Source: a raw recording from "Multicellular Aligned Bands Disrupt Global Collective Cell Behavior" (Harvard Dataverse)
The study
The authors confine primary pig aortic valve interstitial cells to circular collagen islands, microcontact-printed on soft (~20 kPa) polyacrylamide gels, and study how the cells behave as a group. Cell type is inferred from the paper; the files are unlabelled.

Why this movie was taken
It is one of many untreated islands imaged about daily; time-lapses and calcium-depleted islands are separate experiments. One island, nominally 400 µm across, in standard medium (DMEM, 10% FBS). Grey is 10x phase contrast, with no fluorescent marker shown; about 1 µm per pixel (inferred), 550 x 550 pixels. Islands 19-1 and 19-2 are two crops from one camera field. Four frames, culture days 1 to 4: 0, 27.4, 50.8 and 80.1 h; day 1 is about 24 h after seeding. Per the paper, medium was changed every 48 h and a caspase dye (not shown) was added before imaging. Limits: single cells cannot be followed between frames; the island was relocated and cropped each day, so focus, contrast and position vary; any black margin is outside the camera field. Each frame was divided by its smoothed background, then shown at one fixed contrast.

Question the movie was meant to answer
How, if at all, do the number, shape and arrangement of cells on a confined island change over four days of culture?

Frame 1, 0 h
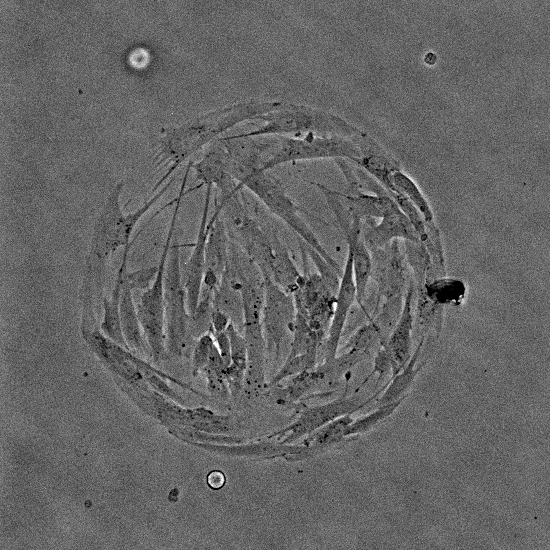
Valve interstitial cells are the fibroblast-like cells that maintain aortic leaflet matrix. In culture, serum and mechanical tension can push them toward contractile myofibroblasts. Here integrins grip the printed collagen, actomyosin pulls on the soft gel, and cadherin junctions can pass force between neighbours. Bare polyacrylamide resists attachment, so the cells share a fixed disc, and crowding, division, death and contraction must all play out inside it. The daily images ask whether this group fills in, reorganises or loses cells.

About a day after seeding, the cells have already attached, spread and polarised into spindles and broad, flat sheets, and together they trace the circular collagen boundary. Rim cells bend along the edge in overlapping arcs, probably because adhesion stops there, while many interior cells lie roughly parallel to one another across the disc. The layer is not yet continuous: open areas remain in the upper part, crossed by long, thin processes that look taut. Fine fibres at the upper-left margin suggest an edge that has pulled back. Dark granules in several cells could be vesicles or adherent debris; phase contrast cannot separate these. The few round bodies off the island are probably unattached or dying cells, but nothing shows widespread death on it.

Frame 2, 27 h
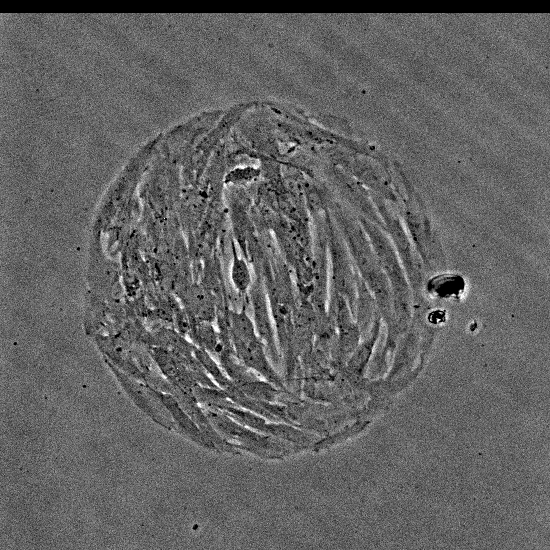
The cells have closed the open areas and turned a patchy layer into a nearly continuous, crowded one. Division is the likeliest source, since serum drives these cells to proliferate and the disc now appears to hold more, narrower spindles; spreading alone would have left broader cells. No daughter pair is recognisable, though, and 27 h would probably allow only about one cycle.

Most of the taut processes that crossed the gaps are no longer distinct, though one long thin process still arches over the layer near the top. Interior cells now lie side by side in near-parallel bands, except at the lower left, where they run about 30° oblique to the rest, while rim cells still follow the boundary. Crowded spindle cells commonly align this way by steric contact, probably aided here by shared actomyosin tension. The brighter phase borders suggest thicker, more laterally compressed cells. Cells again reach the upper-left edge, so any earlier retraction there was temporary.

Two compact, haloed bodies, one centrally with thin processes and one near the top, may be contracting cells, cells lying over neighbours, or, for the central one, a cell rounding up to divide while still tethered by its processes. Death cannot be excluded, but the layer remains intact.

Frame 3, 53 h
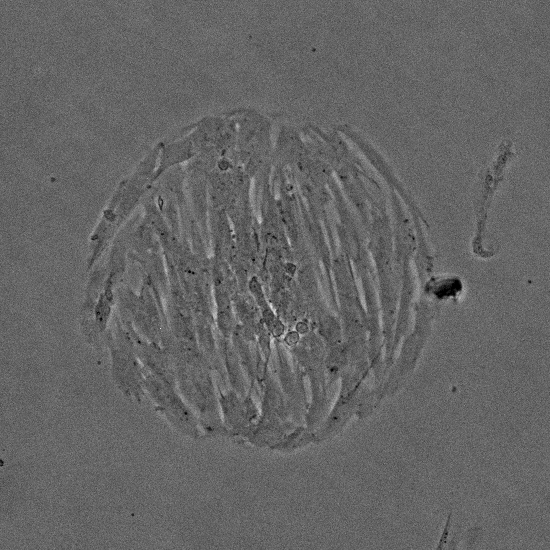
By 51 h the cells have extended their shared alignment across most of the disc. The lower-left group, which ran about 30° off the main axis, has turned to within about 10° of it, so long spindles now run nearly from edge to edge, while some rim cells still curve along the boundary. On a scale where 1 means perfectly parallel, the interior rises from about 0.7 to 0.9. Misaligned neighbours probably rotated or slid into register as crowding and shared actomyosin tension favoured one axis. The layer stays continuous without obvious further crowding, so growth may have slowed, though the softer contrast prevents a count or a judgement of cell thickness.

The two haloed bodies are gone; the cells may have respread, divided or detached. Near the centre, a new cluster of small, sharply outlined round bodies seems to lie on top of the layer. These are more likely extruded or dying cells, or their fragments, than mitoses, but the caspase signal is not shown. The left margin looks ragged, but faint, flat cell edges still reach roughly the previous day's outline, so the group has kept its hold there. Off the island, elongated cells or remnants lie on nominally non-adhesive gel, so confinement may be imperfect.

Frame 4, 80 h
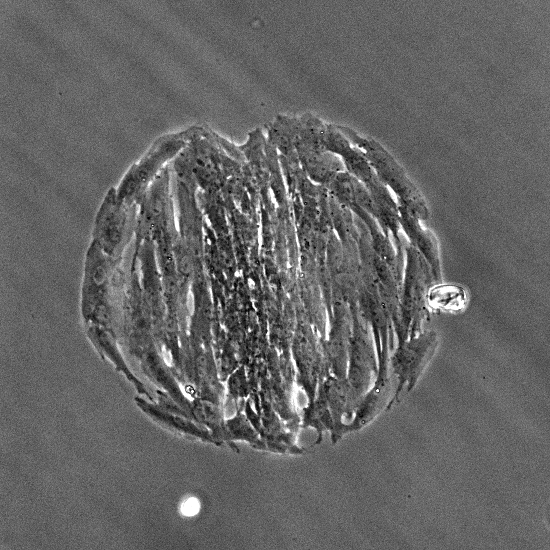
The aligned cells now appear to be pulling away from the island's edge while staying packed inside it. At the top, the margin has drawn inward into a concave notch about 25 µm deep and 80 µm wide. Near the bottom, a rounded clearing at the rim looks about as smooth as bare gel, beside brighter rounded spots that are less certainly gaps. Both lie near the ends of the long spindles, where shared actomyosin tension along their axis would probably load adhesions most; local death or weakened collagen attachment could do the same. Fine tags also trail from rim cells on the lower right flank, so some loosening is not confined to the spindle ends. The layer otherwise holds, so this is local retraction, not collapse. In rat embryonic fibroblasts, confined layers on soft substrates can retract and gather toward the pattern centre [PMC8478414]; this group has not gone that far.

Alignment persists unchanged, with curved cells still lining the rim and broad, flat cells along the left margin. The central spindles form a dense, granular band, perhaps thicker or overlapping from continued growth. Sharper contrast exaggerates this, but the flanks, imaged alike, are less granular, so the band is probably partly real.

The central round bodies have gone, probably shed, and the layer there has no hole. The elongated off-island objects are also gone, so they did not stay attached to the bare gel.

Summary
Valve interstitial cells hold printed collagen through integrins and pull with actomyosin, and junctions can pass force between neighbours. The collagen disc fixes the space available to the group. At 0 h (culture day 1), spread, polarised cells already trace most of the boundary, but gaps remain in the upper part, crossed by taut-looking processes. By 27 h the gaps have closed and what look like more, narrower spindles lie side by side; serum-driven division is the likeliest source, although no mitosis was identified. By 51 h the oblique lower-left group has turned from about 30° to within 10° of the main axis, so spindles run nearly edge to edge while some rim cells still curve along the boundary. Round bodies on the layer at 51 h are absent at 80 h, probably shed. By 80 h the top margin has drawn into a notch about 25 µm deep, and at least one rounded clearing, probably a gap, has appeared near the bottom, while the layer otherwise holds. Tension along the shared axis probably contributes, but force was not measured.

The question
The movie answers this partly. Arrangement is clearest: a patchy group (0 h) becomes nearly continuous (27 h), aligns across most of the disc (51 h) and stays aligned while its edge locally retracts (80 h). Interior orientational order, where 1 means perfectly parallel, goes from about 0.5 to 0.7, 0.9 and 0.9. Shape changes too: a mix of broad cells and spindles gives way to tightly packed spindles in the interior, with curved or broad cells persisting at the rim. Cell number appears to rise between 0 and 27 h; afterwards changing contrast and overlap prevent a count, so growth could have slowed or continued. Daily sampling hides division, death and movement. Three other untreated islands from the same experiment also filled in and aligned, but four islands are still few.

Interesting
1. The final axis lies within about 10° of the average interior direction at 0 h, and an object staying at the right margin suggests the island was not turned. Early cells may seed the group's axis. Two of three other islands also kept their early axis, but the third (15-1) turned by about 45°, so early order does not fix it. Moderate confidence in the resemblance, low in the cause. Test: track labelled nuclei and compare early and late orientation across many islands.

2. The notch and clearing at 80 h lie near opposite ends of the spindles, where the interior axis meets the rim at a steep angle. Two of three other islands (7-1 and 15-1) also show edge notches near an axis end on the same day. Spindle-shaped cells in a disc typically form two alignment defects [PMC8767198], and in epithelial layers on soft gels holes correlate with such defects [PMC13469578]. Tension or a mismatch in alignment may weaken adhesion there. Moderate confidence in the location, low in the cause; the brighter rounded spots could be vacuoles or swollen cells. Test: traction microscopy with live adhesion and caspase reporters, with and without blebbistatin.

3. The central band is dense and granular at 80 h, with fine texture about 1.5 times that of the flanks, against about 1.2 at 51 h. Other islands show a similar central band that day. It could mean overlapping cells, vesicles or deposited matrix. Moderate confidence that it is real, since the flanks share the same contrast; low in the cause. Test: confocal sections with nuclear, actin, lysosomal and collagen or fibronectin labels.

